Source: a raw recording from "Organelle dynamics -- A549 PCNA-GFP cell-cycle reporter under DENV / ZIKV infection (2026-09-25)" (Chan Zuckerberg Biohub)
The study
Live A549 human lung adenocarcinoma cells with endogenously tagged PCNA-GFP, a reporter of DNA replication foci and so of S phase, were left uninfected or infected with Dengue or Zika virus at MOI 5 (70,000 cells seeded per well) and imaged in 3D on the mantis correlative label-free and light-sheet microscope.

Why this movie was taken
It is one of 33 fields of the uninfected control, well C2, collected for comparison with the Dengue (C3) and Zika (C4) wells; it was not chosen for what it shows. Left panel: PCNA fluorescence, white. Right panel: label-free phase of the same field, one plane. 91 frames, 30 min apart, from 3 to 48 h after the other wells were infected; 0.227 µm per pixel. The fluorescence is a projection that may not span the cells' whole depth, reduced in size, with gamma 0.55 and fixed contrast; the brightest parts can saturate. Bleaching, drift and focus are uncorrected. Fields of one well can overlap, so they are not independent replicates. The machine-predicted nucleus and membrane channels are not shown.

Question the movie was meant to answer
Without virus, how do PCNA signal, cell division, cell number and cell shape behave over these 45 h, as a baseline for the infected wells?

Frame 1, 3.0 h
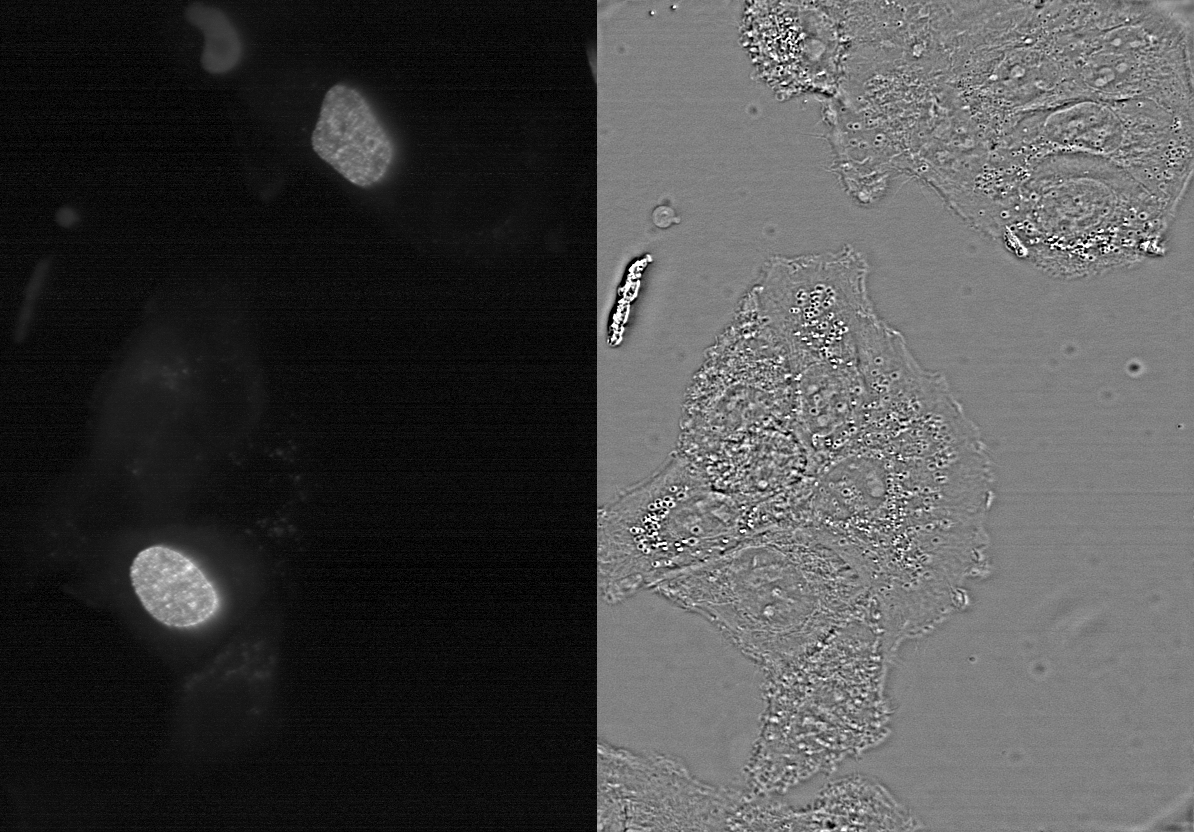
These are A549 cells, an epithelial lung adenocarcinoma line, growing as islands with bare substrate between them. PCNA is the sliding clamp that encircles DNA and tethers polymerases at replication forks. In other cultured cells it is diffuse in the nucleus in G1 and G2, gathers into foci during S phase as the clamp loads, and disperses through the cell at mitosis. The uninfected well asks how often this cycle turns, and how cells divide, spread and move, when no virus interferes.

Two nuclei, one in each main island, carry strong PCNA signal with a mottled, punctate texture, so both are probably replicating DNA. The lower one, with its bright rim, may be in mid S phase, although a single frame cannot fix the stage. A bent nucleus in the granular cell at the top is much dimmer. Phase shows several other intact nuclei with nucleoli but almost no PCNA signal; those cells may be resting with little PCNA, or may lack the tag, so the reporter covers only part of the population.

The cells are flat and attached, with thin ruffled margins facing open space, and none is rounded for mitosis. Many hold refractile vesicles, probably lipid droplets or lamellar-type bodies, and the faint cytoplasmic specks are probably autofluorescent lysosomes.

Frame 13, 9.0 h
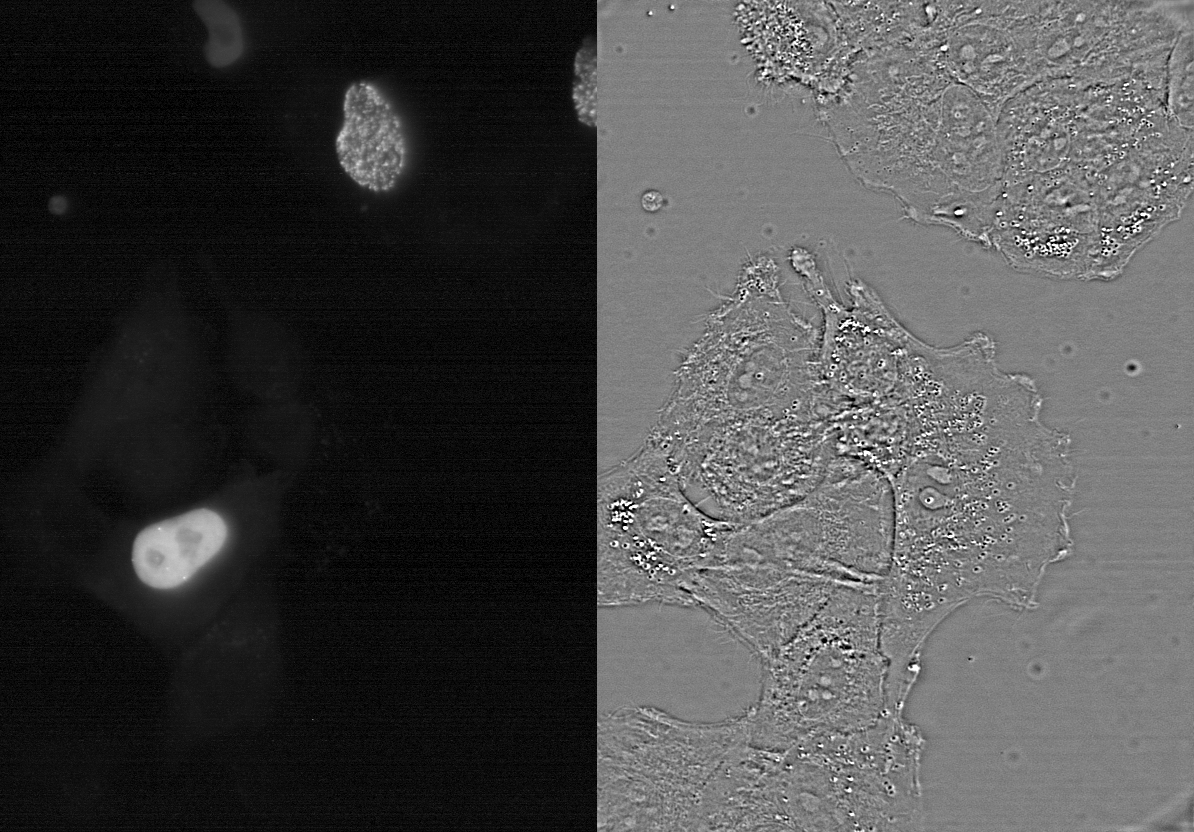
The PCNA-positive cell in the lower island finishes replicating its DNA and probably enters G2. Its fine, rim-weighted pattern develops patches beside the nucleoli by 4-5 h, then fewer, larger foci that are boldest at 8 h, consistent with late-replicating heterochromatin. At 8.5 h only a few specks remain, and by 9 h PCNA fills the nucleoplasm around dark nucleoli: the clamps have unloaded, but the protein remains. This ordered sequence supports the earlier mid-S reading.

The upper nucleus instead sharpens from a mottle into many discrete foci by 9 h, so it is still replicating and was probably at an earlier point of S phase than the lower one at 3 h. Another nucleus full of foci comes partly into view at the edge of the field, while the bent one stays dim and uniform.

Cells without strong PCNA signal divide as well. In the upper island one rounds and is a pair of rounded daughters at 4 h, flat again by 4.5 h; its neighbour does the same at 6.5 h and is flat by 7 h. In the lower island another rounds at 8.5 h and is flattening by 9 h. That island's large granular cell pushes its broad lamella into open space, reshaping its contacts with neighbours.

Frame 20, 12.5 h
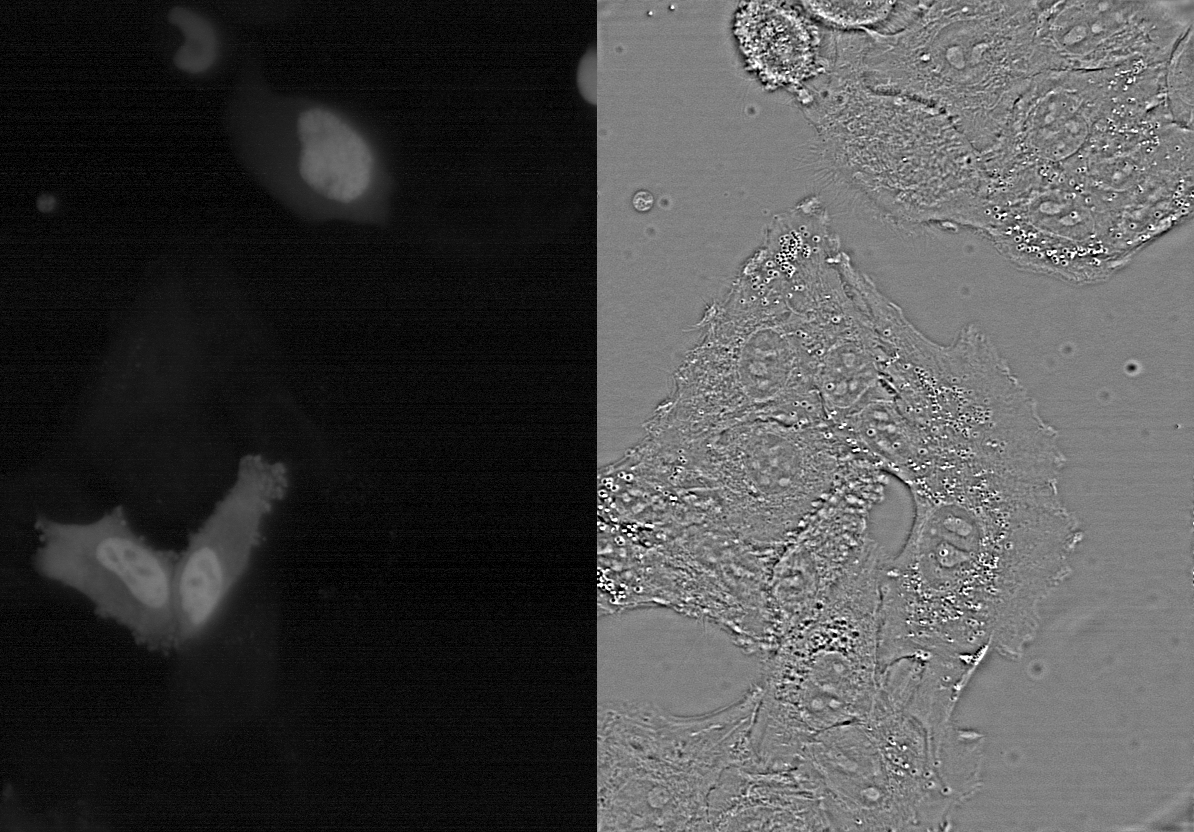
The lower PCNA-positive cell divides, confirming that it had entered G2. At 10 h its nucleolar shadows fade and PCNA leaks into the cytoplasm, as expected when the nuclear envelope becomes permeable. At 10.5 h a furrow cuts between two darker masses, probably the separated chromosomes that exclude PCNA, so division came two hours after the replication foci vanished. By 11 h the two daughters respread with blebbing margins while nucleoli reappear and PCNA concentrates in nuclei without foci, consistent with early G1 re-import. Each nucleus is dimmer, probably because the parental pool is shared and part remains cytoplasmic.

The upper nucleus follows the same path: coarse foci at 10 h disperse by 11 h, then at 12.5 h PCNA spills out and the cell edge retracts, leaving fine fibres, so it is entering mitosis. The nucleus at the field's edge also loses its foci by 11 h; at 12.5 h its PCNA is dimmer and even, without nucleolar shadows, so it may be entering mitosis too.

An unlabelled cell at the lower island's edge rounds at 11 h and flattens by 11.5 h, possibly dividing. The granular cell with the bent nucleus rounds by 12.5 h, but its PCNA stays confined, arguing against open mitosis so far.

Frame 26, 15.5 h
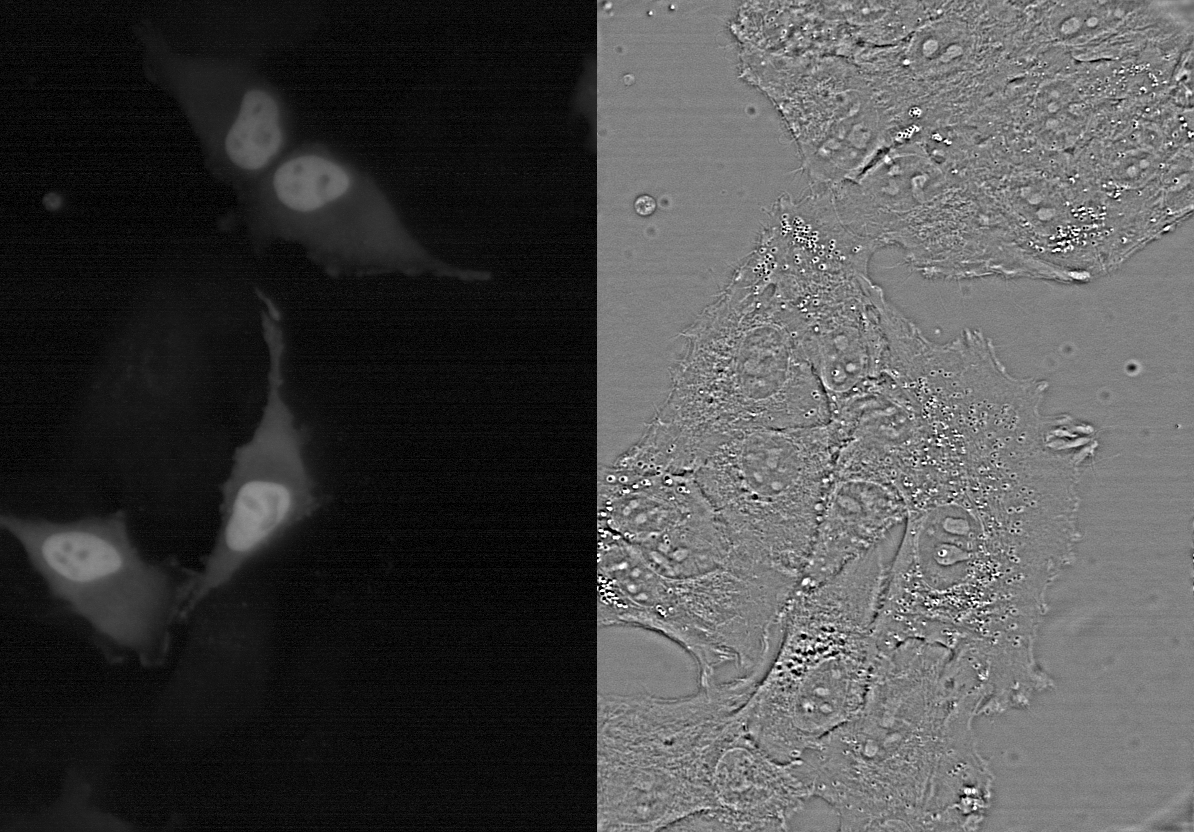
The upper PCNA-positive cell completes mitosis, with daughters present by 13.5 h, again 2-2.5 h after its foci dispersed. At 13 h it is rounded, with PCNA spread through the cell but fainter over two parallel bands, probably the separating chromosomes, and retraction fibres at opposite ends. The daughters separate along that same line, fitting work in other cells where such adhesions orient the spindle. They bleb at 13.5-14 h, then flatten and smooth as the cortex probably relaxes, while PCNA re-enters nuclei whose dark nucleoli reappear. One of these sister nuclei becomes lobed.

The lower daughters also show no foci, so they are probably still in G1. One sends a thin process between its neighbours by 15 h; the process thickens and the nucleus shifts toward it, consistent with migration away from the sister.

The granular cell with the bent nucleus blebs violently at 13 h as its signal breaks into pieces, then becomes diffuse. By 14.5 h its PCNA signal is gone and only a granular heap remains among its neighbours. This is probably apoptosis, though an abnormal division remains possible. An unlabelled cell in the lower island rounds at 14 h and promptly reflattens, possibly dividing.

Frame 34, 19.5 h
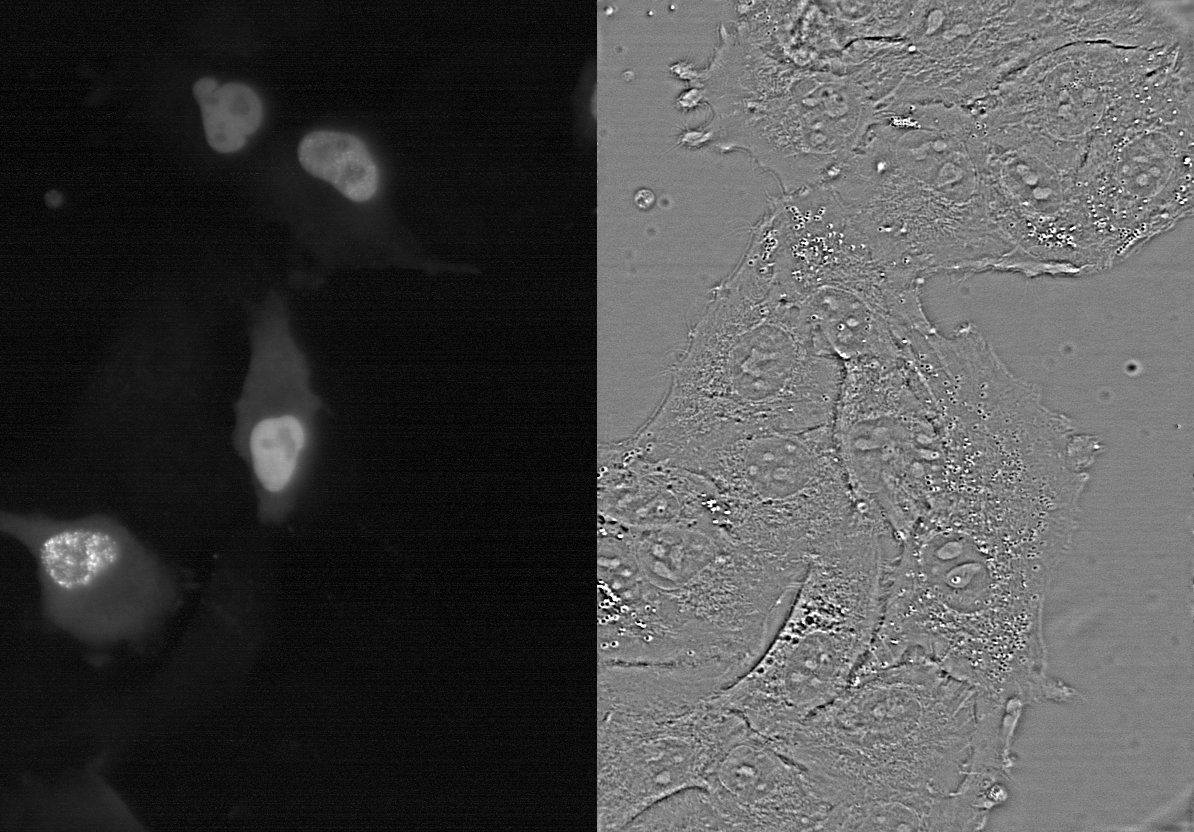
The lower PCNA-positive daughter that stayed behind enters S phase, about 9 h after division, giving a first estimate of G1 length here. Its nucleus is smooth at 19 h and packed with discrete foci at 19.5 h, an abrupt shift that fits licensed origins firing and PCNA being loaded at many forks. The unlobed nucleus of the upper pair turns finely granular in the same half-hour, probably also starting replication; as a daughter of the division completed by 13.5 h, its G1 lasted only about 6 h.

Sisters need not keep step: the migrating lower daughter remains without foci, as does the lobed upper nucleus. That migrating cell loses its thin rear link by 17 h, broadens its leading process and carries its nucleus farther between neighbours, probably by actomyosin contraction. The upper pair also separates.

Unlabelled cells shrink the bare gap in the lower island to a small remnant by 18.5 h and seal it by 19.5 h, probably by spreading, making the sheet more continuous.

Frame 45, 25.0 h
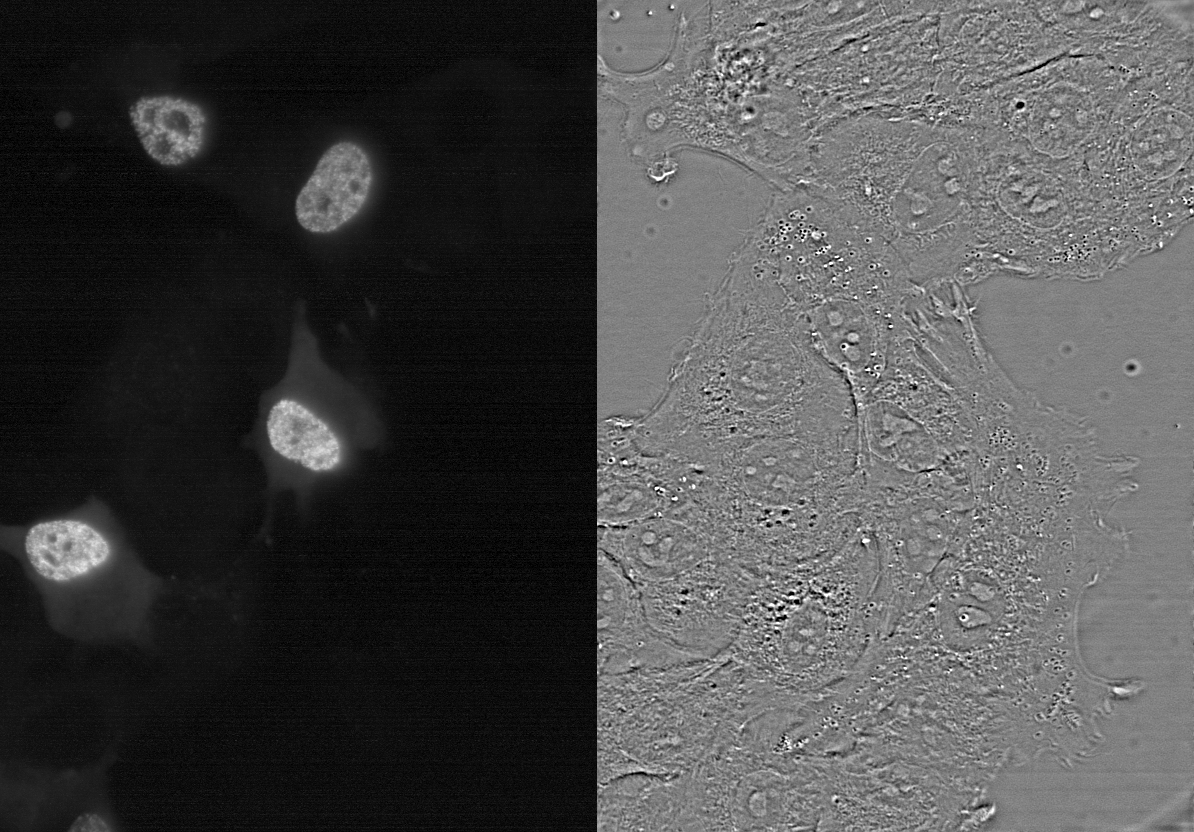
All four tracked PCNA-positive nuclei are now in S phase, having entered one by one. The migrating lower daughter is almost smooth at 20.5 h but packed with foci by 21 h, giving a G1 of about 10.5 h, some 1.5 h longer than its sister's. The lobed upper nucleus switches between 23.5 and 24 h, about 4.5 h after its own sister. Sisters therefore commit separately, perhaps because they reach the CDK2 activity needed for origin firing at different times.

Each nucleus starts with distinct foci around dark nucleoli; in the three earlier starters these become a finer, denser mesh, probably as more replicons fire. The upper nucleus that started first also enlarges and rounds, consistent with S-phase growth. None loses its foci, so even the lower stay-behind daughter is still replicating after 5.5 h.

The migrating cell stalls, putting out a side lobe while its leading process narrows. Unlabelled cells extend lamellae from both islands into open space and keep cycling: one at the lower edge rounds at 21 h and is flat by 21.5 h, and one in the upper island contracts on retraction fibres at 24.5 h, reflattening by 25 h. Both are probably mitoses.

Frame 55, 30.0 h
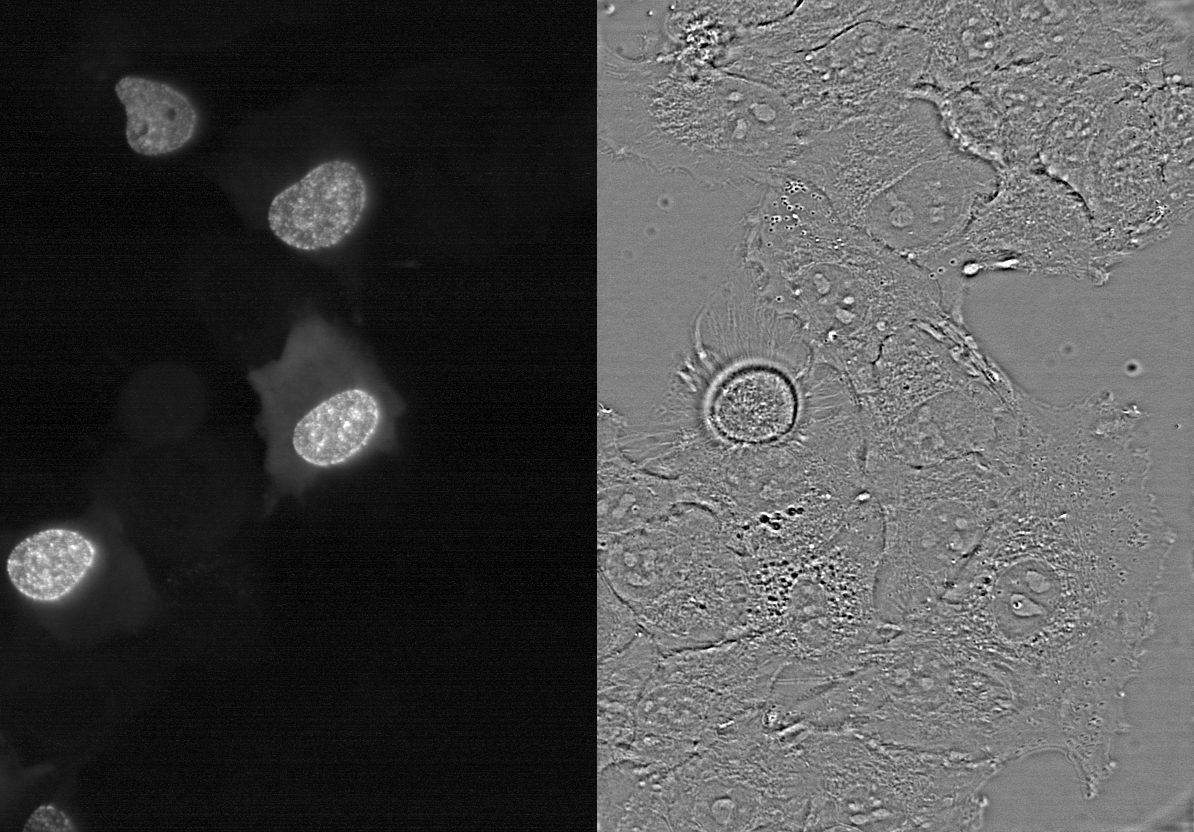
The three earlier-starting PCNA nuclei move from early into mid S phase: their fine mesh gives way by 28.5-30 h to coarser foci along the rim and in interior patches, as replication probably shifts toward peripheral and heterochromatic DNA. The lower stay-behind daughter is still replicating about 10.5 h after it began, so S phase here outlasts that G1. The lobed nucleus, latest to start, instead becomes notched and finely grained; it is probably still in early S, its forks too small to resolve.

The migrating daughter withdraws its pointed process and spreads a broad, ruffled lamella by 28.5 h, so it keeps remodelling its shape while copying DNA.

Unlabelled cells divide in a cluster. One rounds in the lower island at 27 h and one in the upper island at 27.5 h, each on retraction fibres and flat again half an hour later. A third rounds at 29 h and has split into two rounded daughters at 29.5 h, while its neighbour contracts at 29.5 h and flattens by 30 h. Another is rounded in the lower island at 30 h, anchored by radiating retraction fibres. Cells with almost no PCNA signal are therefore cycling, so many probably lack the tag.

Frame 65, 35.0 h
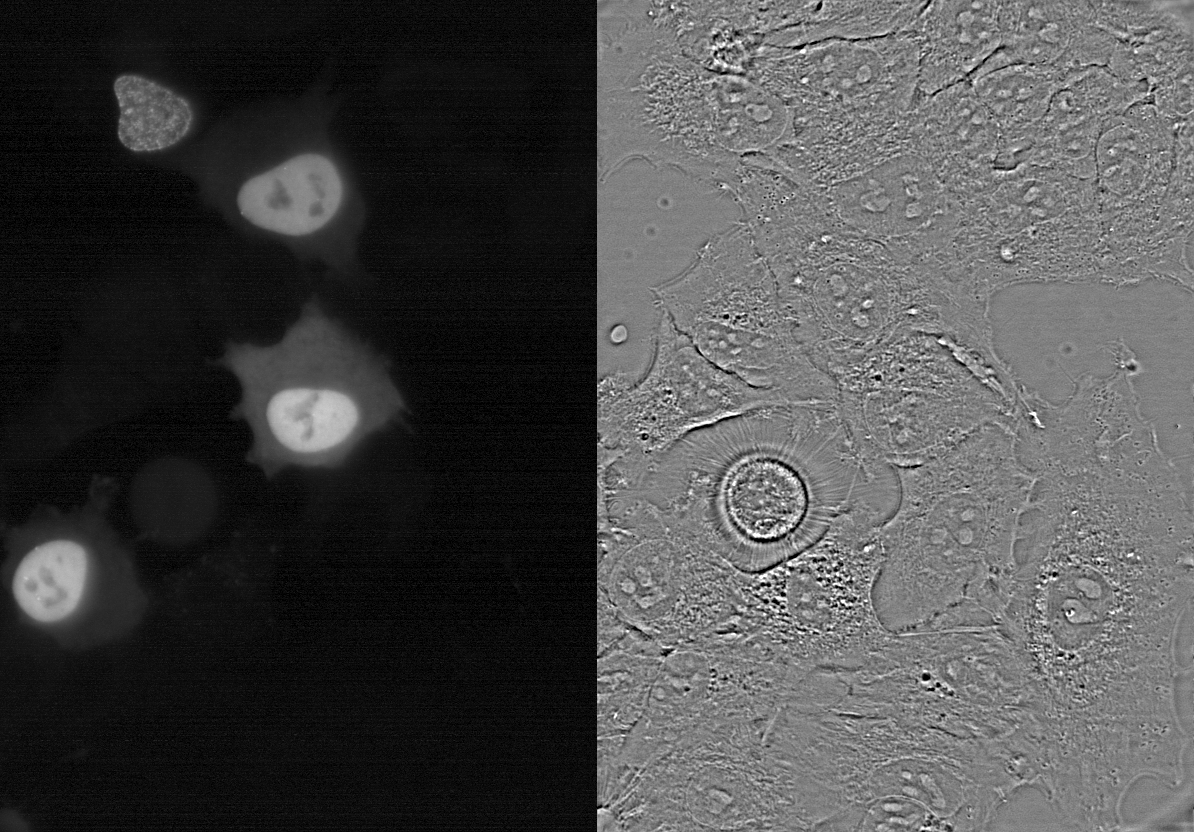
The three earlier-starting PCNA-positive cells finish replicating almost together. At 31.5 h their rims and interiors still carry mid-S foci; by 33.5 h these have become fewer, larger and intense, fitting late-replicating heterochromatin. At 34 h the upper and middle nuclei keep only scattered clusters while PCNA refills the nucleoplasm; they are smooth by 34.5 h, and the lower nucleus follows by 35 h. Their clamps have unloaded, probably through the ATAD5 complex, which in humans only unloads PCNA (PMC11563871), and the cells have probably entered G2. S phase therefore lasted roughly 13.5-15.5 h, well beyond G1. The migrating, now middle, sister began 1.5 h after the lower one yet finished half an hour before it. A fifth PCNA-positive nucleus, at the bottom edge of the field, turns smooth earlier, by 32.5 h.

The lobed nucleus, latest to start, remains finely punctate and is still replicating.

The cell rounded at 30 h had reflattened by 31 h, supporting mitosis. A different cell without strong PCNA rounds by 35 h, its retraction fibres still spanning its former footprint, probably entering mitosis.

